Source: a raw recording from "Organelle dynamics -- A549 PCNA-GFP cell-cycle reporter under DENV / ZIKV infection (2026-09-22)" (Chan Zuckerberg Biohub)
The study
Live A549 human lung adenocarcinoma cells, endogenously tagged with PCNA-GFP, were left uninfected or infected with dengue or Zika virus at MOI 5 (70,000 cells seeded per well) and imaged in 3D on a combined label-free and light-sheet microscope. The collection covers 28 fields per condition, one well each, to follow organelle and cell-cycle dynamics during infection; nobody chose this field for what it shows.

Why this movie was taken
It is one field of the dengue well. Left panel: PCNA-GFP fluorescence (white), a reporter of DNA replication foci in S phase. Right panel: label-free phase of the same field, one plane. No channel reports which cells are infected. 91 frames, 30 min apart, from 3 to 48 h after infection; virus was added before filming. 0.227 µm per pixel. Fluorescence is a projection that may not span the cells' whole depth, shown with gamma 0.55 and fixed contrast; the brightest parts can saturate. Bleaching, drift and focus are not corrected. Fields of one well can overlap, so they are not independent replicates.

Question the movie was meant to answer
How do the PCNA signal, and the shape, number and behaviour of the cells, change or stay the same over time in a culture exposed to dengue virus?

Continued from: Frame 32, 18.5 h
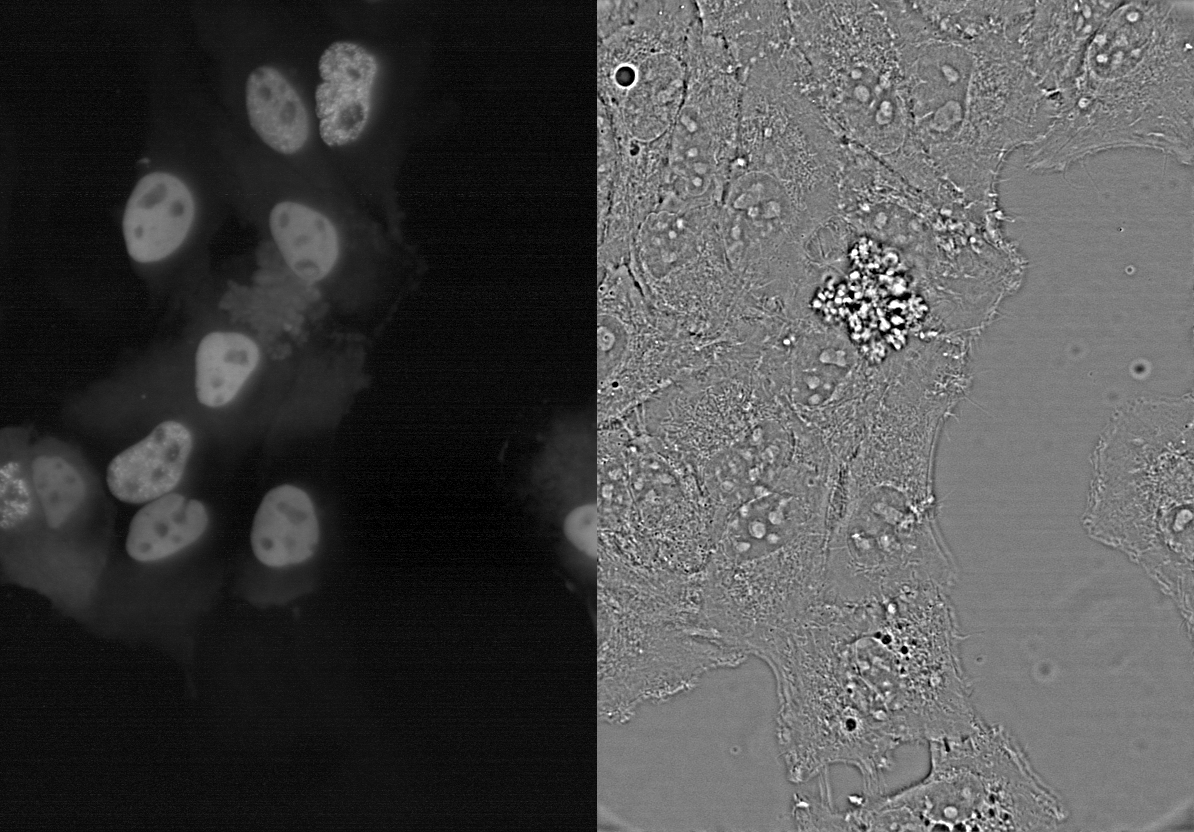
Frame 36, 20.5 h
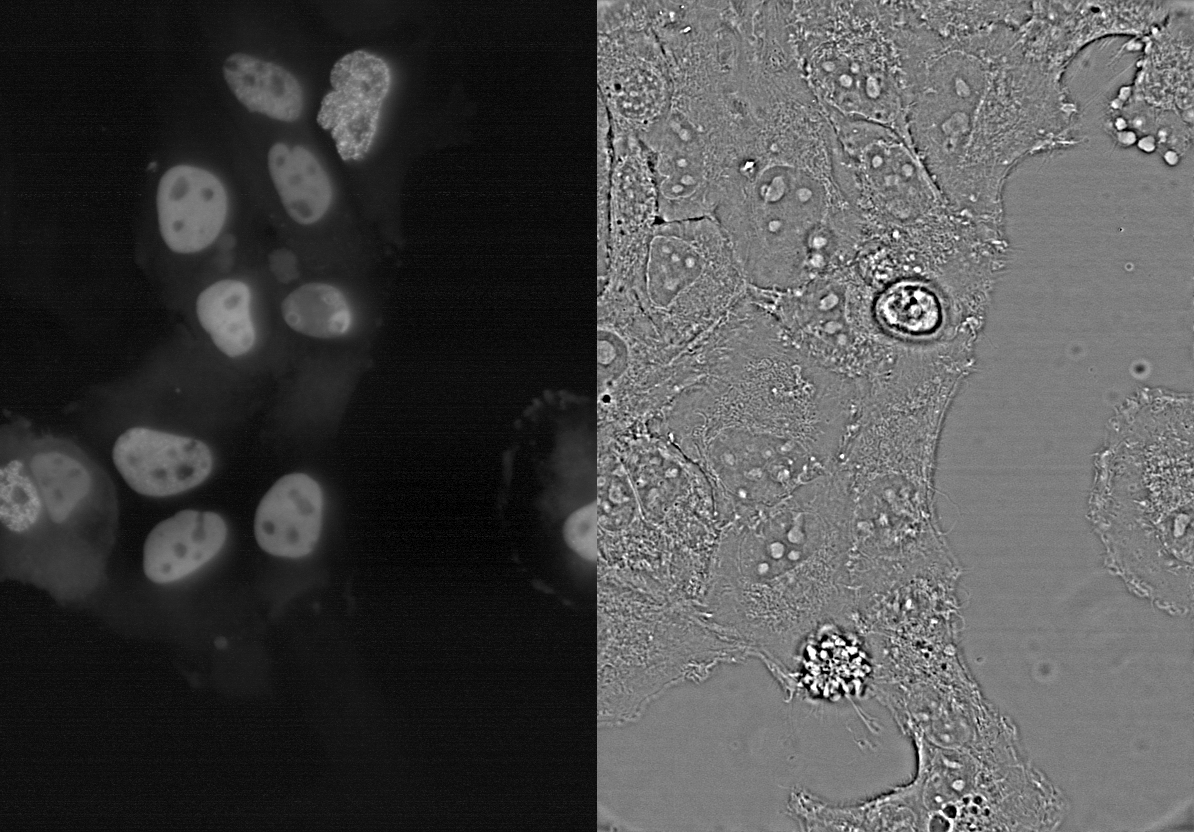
A second cell now appears to be dying while the first corpse condenses. One PCNA-dim, droplet-rich cell retracts by 19.5 h, bursts into blebs by 20.0 h and is a smaller cluster on retraction fibres at 20.5 h. This resembles the earlier death, so apoptosis is more likely than mitosis, although a droplet-rich cell here blebbed and recovered before. The first corpse merges from many blebs into one smooth, sharply bounded body with concentrated PCNA pockets, leaving fragments nearby. The neighbouring G1 nucleus becomes indented beside it, so engulfment by that cell is possible but not shown. Two deaths could reflect dengue or culture stress.

Replication is uneven. The lobed nucleus is still densely focal after at least 5 h of S phase, but in the two nuclei that lit up at 17.5 and 18.0 h the foci have faded to a faint mottle, without any late-S clusters. Their S phase cannot be complete after 2-3 h, so either active sites are now too fine to resolve or replication has stalled; PCNA alone cannot tell which. One left-edge daughter replicates while its sister remains focus-free, so the sisters are out of step. A PCNA-dim cell at the upper right rounds on retraction fibres, then respreads with blebs, probably after dividing.

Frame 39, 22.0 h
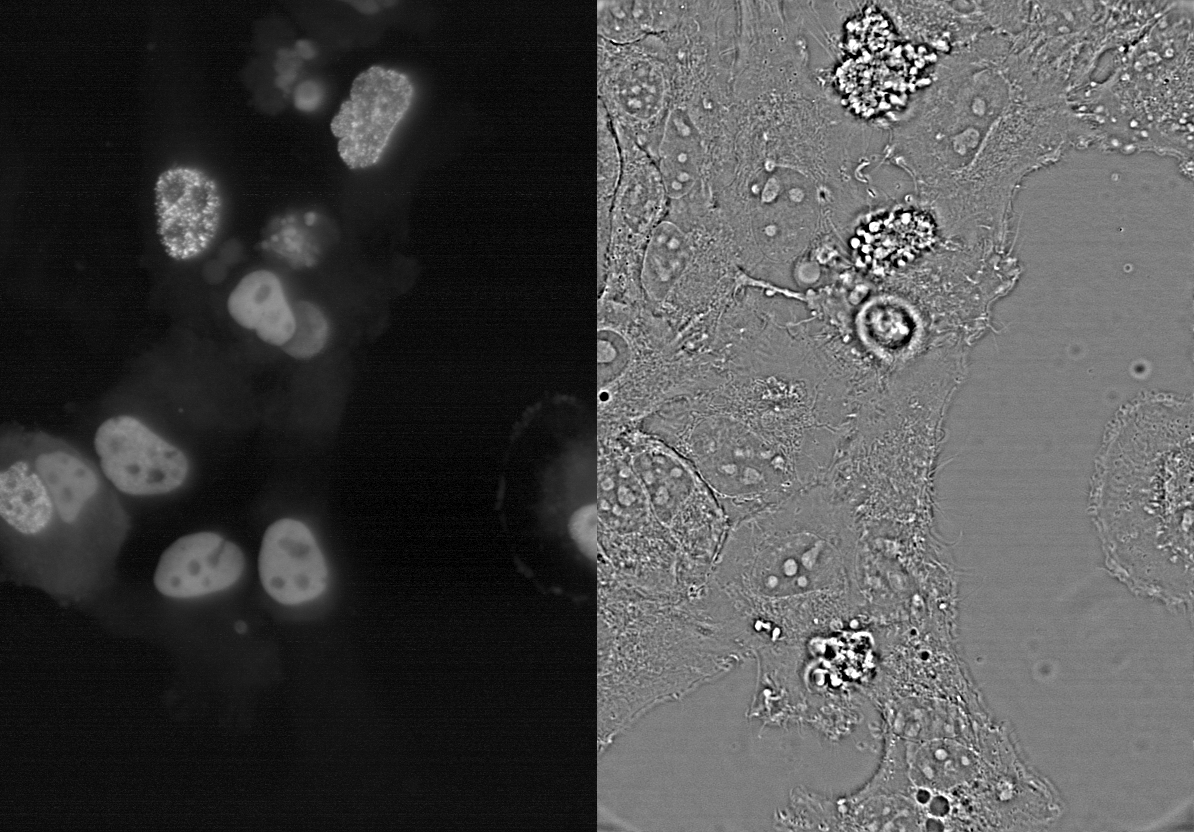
Two more PCNA-positive cells die in quick succession, probably by apoptosis. The uppermost cell, which lit up with foci at 17.5 h and had since faded to a faint mottle, contracts into blebs by 21.0 h with its nucleus still recognisable; its focus-free neighbour below follows by 21.5 h. That neighbour is the sister of the first cell to die, so both daughters of the 14.0 h division have now been lost, within 8 h of birth. Both nuclei break up into PCNA-containing bodies, and by 22.0 h the cells are compact clusters. Death therefore isn't confined to one cell-cycle phase. The loss of both sisters makes damage or infection inherited from the mother plausible, but light stress or signals between neighbours could also explain the clustering.

Nearby, the large G1 nucleus is uniform at 21.5 h but full of bright foci on a depleted nucleoplasm at 22.0 h. Since its cell stays flat, this favours S-phase entry about 11 h after birth, though damage-induced PCNA loading is possible. The lobed nucleus remains focal, so replication continues beside dying cells.

The first corpse rounds up and presses into the neighbouring nucleus as its PCNA pockets fade, strengthening the case for engulfment. The droplet-rich cluster coarsens without respreading, supporting death.

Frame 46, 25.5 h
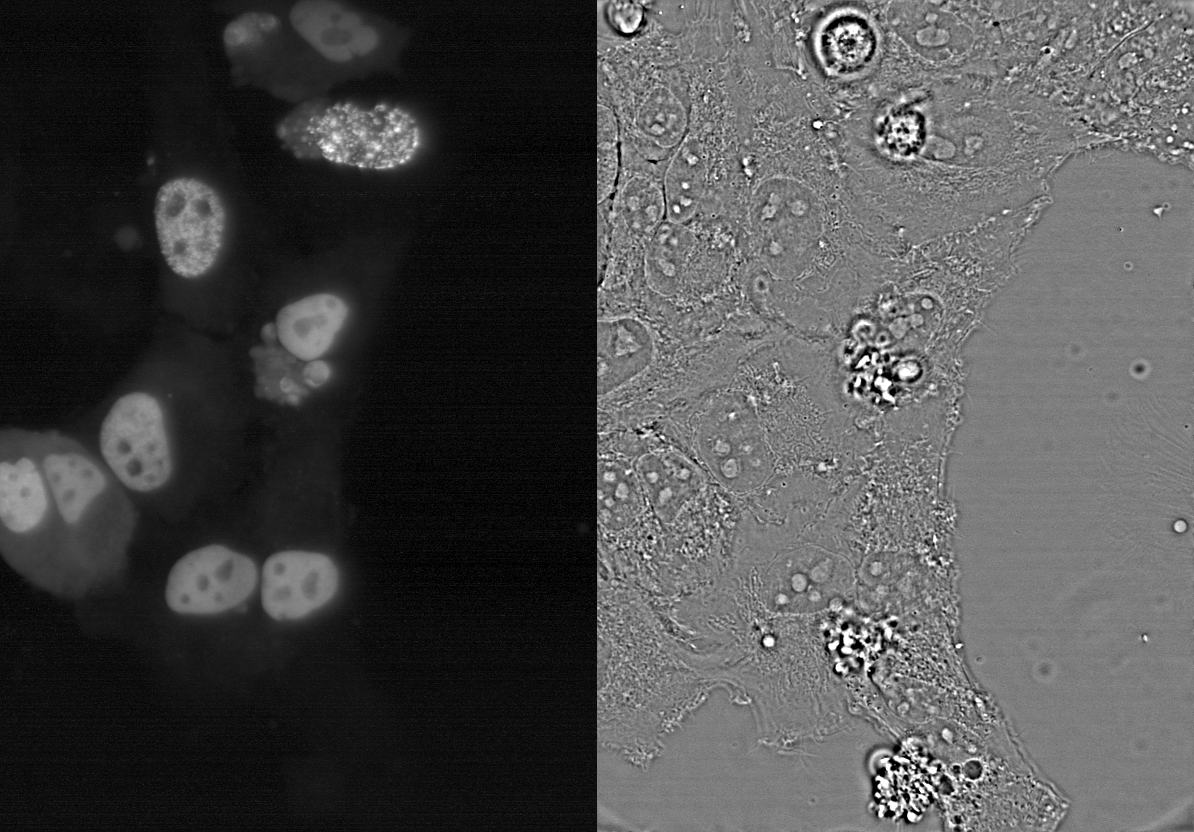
DNA replication advances in one nucleus but falters in others, alongside further cell death. The lobed nucleus passes from fine mottling to coarse, bright PCNA clusters between 24.5 and 25.5 h, consistent with late S phase about 10 h after entry. In the large nucleus that filled with foci at 22.0 h, they fade almost completely by 23.5 h and return with rim foci by 25.5 h. The left-edge nucleus, replicating since 18.0 h, is still focal at 24.5 h but almost even by 25.0-25.5 h without showing coarse late-S clusters. Completed replication, a pause, or sites too fine to resolve are all possible; loss of focus is less likely because nearby nuclei stay sharp.

A fifth cell, droplet-rich and at the bottom, bursts into blebs by 24.5 h and is a compact cluster by 25.5 h, probably apoptotic. The uppermost corpse rounds into a smooth body by 24.0 h, as the first did earlier. The first breaks into granular fragments from 23.0 h but stays against its neighbour's nucleus, fitting either degradation inside that cell or membrane rupture outside it.

The right-edge cell abruptly leaves view by 25.5 h, leaving apparent retraction fibres; mitotic rounding and death are both possible.

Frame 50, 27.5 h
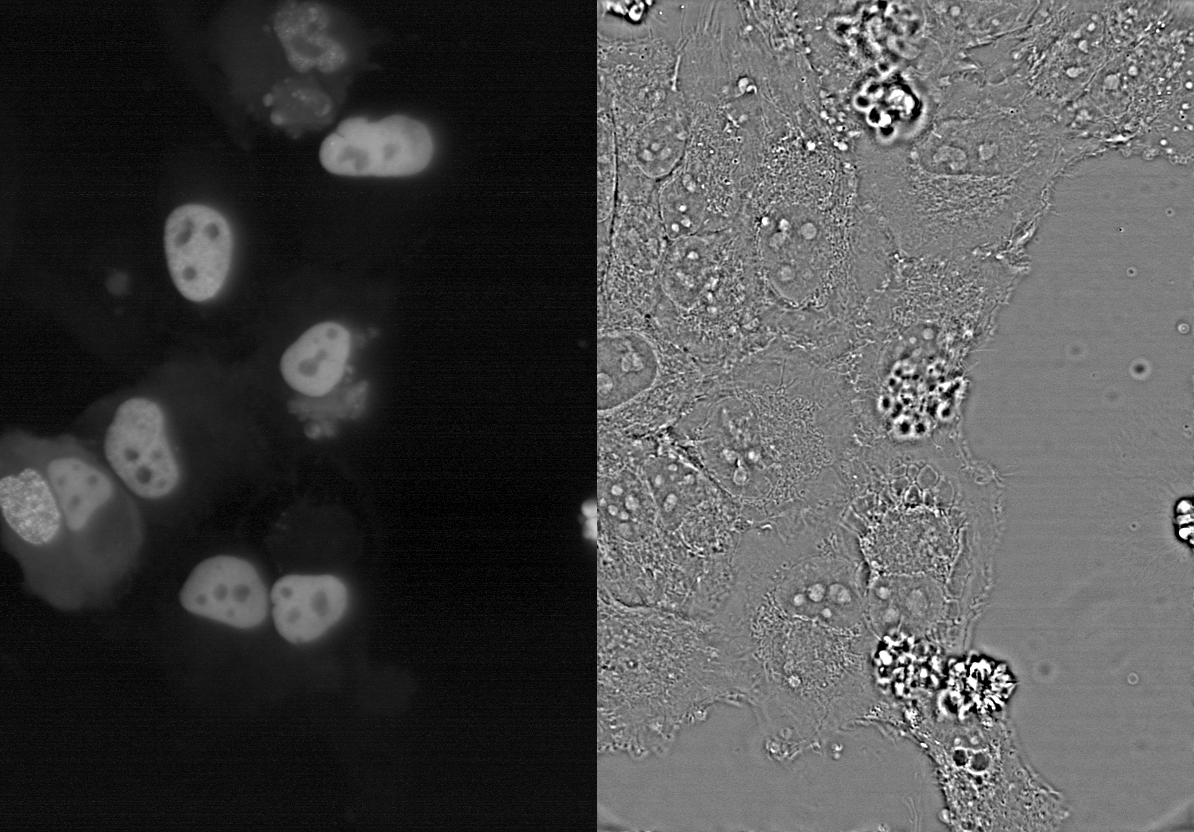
One S phase ends, another resumes, and cells keep dying. In the lobed nucleus, PCNA clusters shrink to a few specks by 26.5 h and it is uniform by 27.0 h, consistent with G2 after 11 h or so of replication. The leftmost nucleus of the left-edge pair, almost even from 25.0 to 26.5 h, regains foci at 27.0 h and is sharply focal by 27.5 h. It had already replicated from 18.0 h, so this looks like a pause or dim stretch within one S phase rather than a first entry; its sister stays even. The large nucleus loses most of its foci between 27.0 and 27.5 h, only 5.5 h after they appeared and without coarse late-S clusters, so here too a stall is more likely than completion.

A flat PCNA-dim cell beside the lower corpse bursts into blebs by 26.5 h and stays compact, probably another apoptosis. The right-edge cell returns as a lobed, PCNA-bright body that doesn't respread by 27.5 h, now favouring death over mitosis.

The smooth uppermost corpse breaks into vesicles by 27.0 h. The topmost nucleus beside it, folded and even until then, turns patchy at 27.5 h: first replication foci, overlying debris or nuclear damage could explain it.

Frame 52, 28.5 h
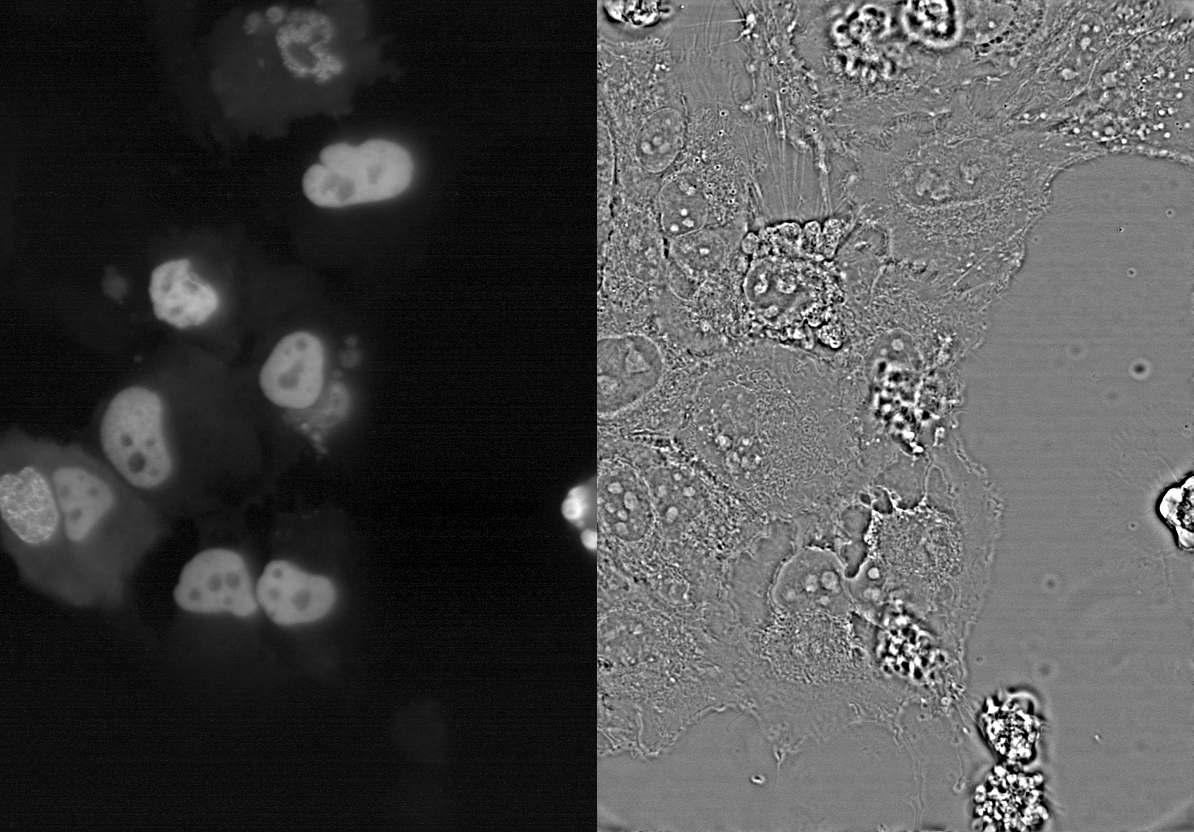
A flat cell enters probable apoptosis between 28.0 and 28.5 h. Its oval nucleus, which filled with foci at 22.0 h and lost them by 27.5 h, is smooth and intact at 28.0 h, then shrinks into a bright, wrinkled mass with nucleoli still visible, while its cytoplasm contracts into blebs on long retraction fibres. Mitosis is unlikely because PCNA stays in the nucleus and becomes concentrated there, as expected if the nucleus condenses inside an intact envelope. The last flat droplet-rich cell at the bottom also retracts by 28.0 h into the row of corpses, and two of these masses have shifted outward onto bare substrate by 28.5 h, suggesting another death and weakened adhesion.

Meanwhile a new round of replication probably starts. The topmost nucleus, patchy at 27.5 h, is clearly focal at 28.0-28.5 h, with bright PCNA around dark nucleoli in a flat, intact cell. That favours S-phase entry over nuclear damage, although debris of the nearby corpse overlies the cell. The lobed nucleus below stays smooth, consistent with G2, and the leftmost nucleus keeps its foci beside its even sister. Accumulating deaths could reflect late dengue effects or culture and light stress; these frames cannot decide.

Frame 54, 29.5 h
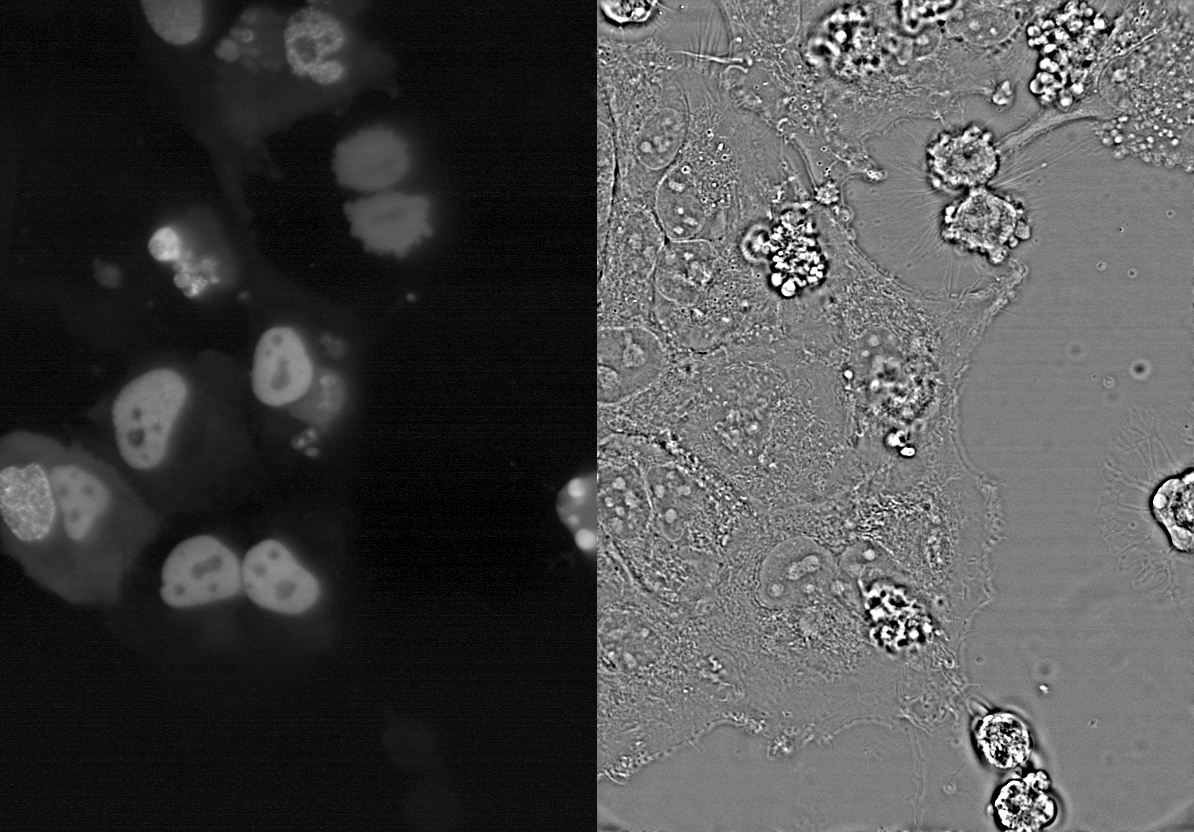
Cell division, DNA replication and apoptosis now proceed side by side. The lobed nucleus, even since 27.0 h, still holds its PCNA at 29.0 h, although it has narrowed to a dumbbell as the cell starts to contract. By 29.5 h two blebbing daughters lie on retraction fibres with PCNA dispersed through them, so envelope breakdown and chromosome separation took no more than about 30 min. About 11 h of S phase was therefore followed by a G2 of only 2-2.5 h, and the nucleus's irregular shape did not prevent division. Above it, the topmost nucleus stays focal with its outline intact, supporting S phase.

The cell that shrank at 28.5 h is confirmed as dying: by 29.0 h its nucleus has broken into smooth, PCNA-bright bodies and smaller fragments, typical of apoptosis. A PCNA-dim cell at the upper right also bursts into blebs and is a coarse cluster by 29.5 h, probably another death. The leftmost nucleus keeps replicating beside its focus-free sister.

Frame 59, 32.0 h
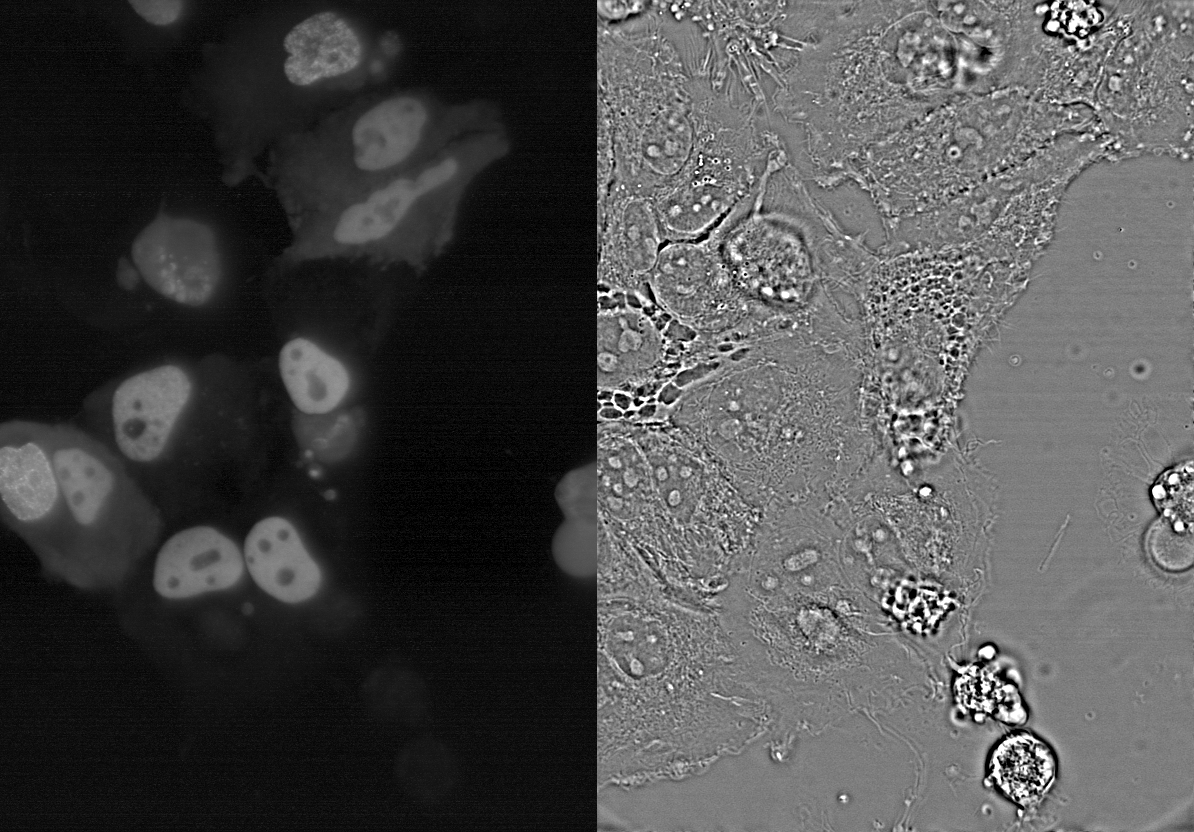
The two newest daughters survive division: they flatten by 30.0 h, and by 31.0 h PCNA is being re-imported into nuclei with visible nucleoli, although much remains cytoplasmic. One nucleus is long and thin, the other lobed, so the mother's irregular shape may be partly inherited or follow the cells' spreading.

The recent apoptotic corpse changes state. Between 30.5 and 31.0 h, its PCNA-bright nuclear body disappears and PCNA spreads through a smooth, rounded mass with remaining puncta, suggesting that the nuclear fragments break down while the outer membrane still retains protein. The right-edge corpse swells a PCNA-containing balloon by 31.5 h, probably a step toward secondary necrosis.

Two intact cells, one carrying the first corpse's debris and one PCNA-dim cell at the left, fill with honeycomb vacuoles from about 30.5-31.0 h. Swollen ER or endolysosomes are possible, but neither dengue nor debris uptake is shown to cause this. The leftmost nucleus keeps replicating, with sharper rim foci fitting mid S.

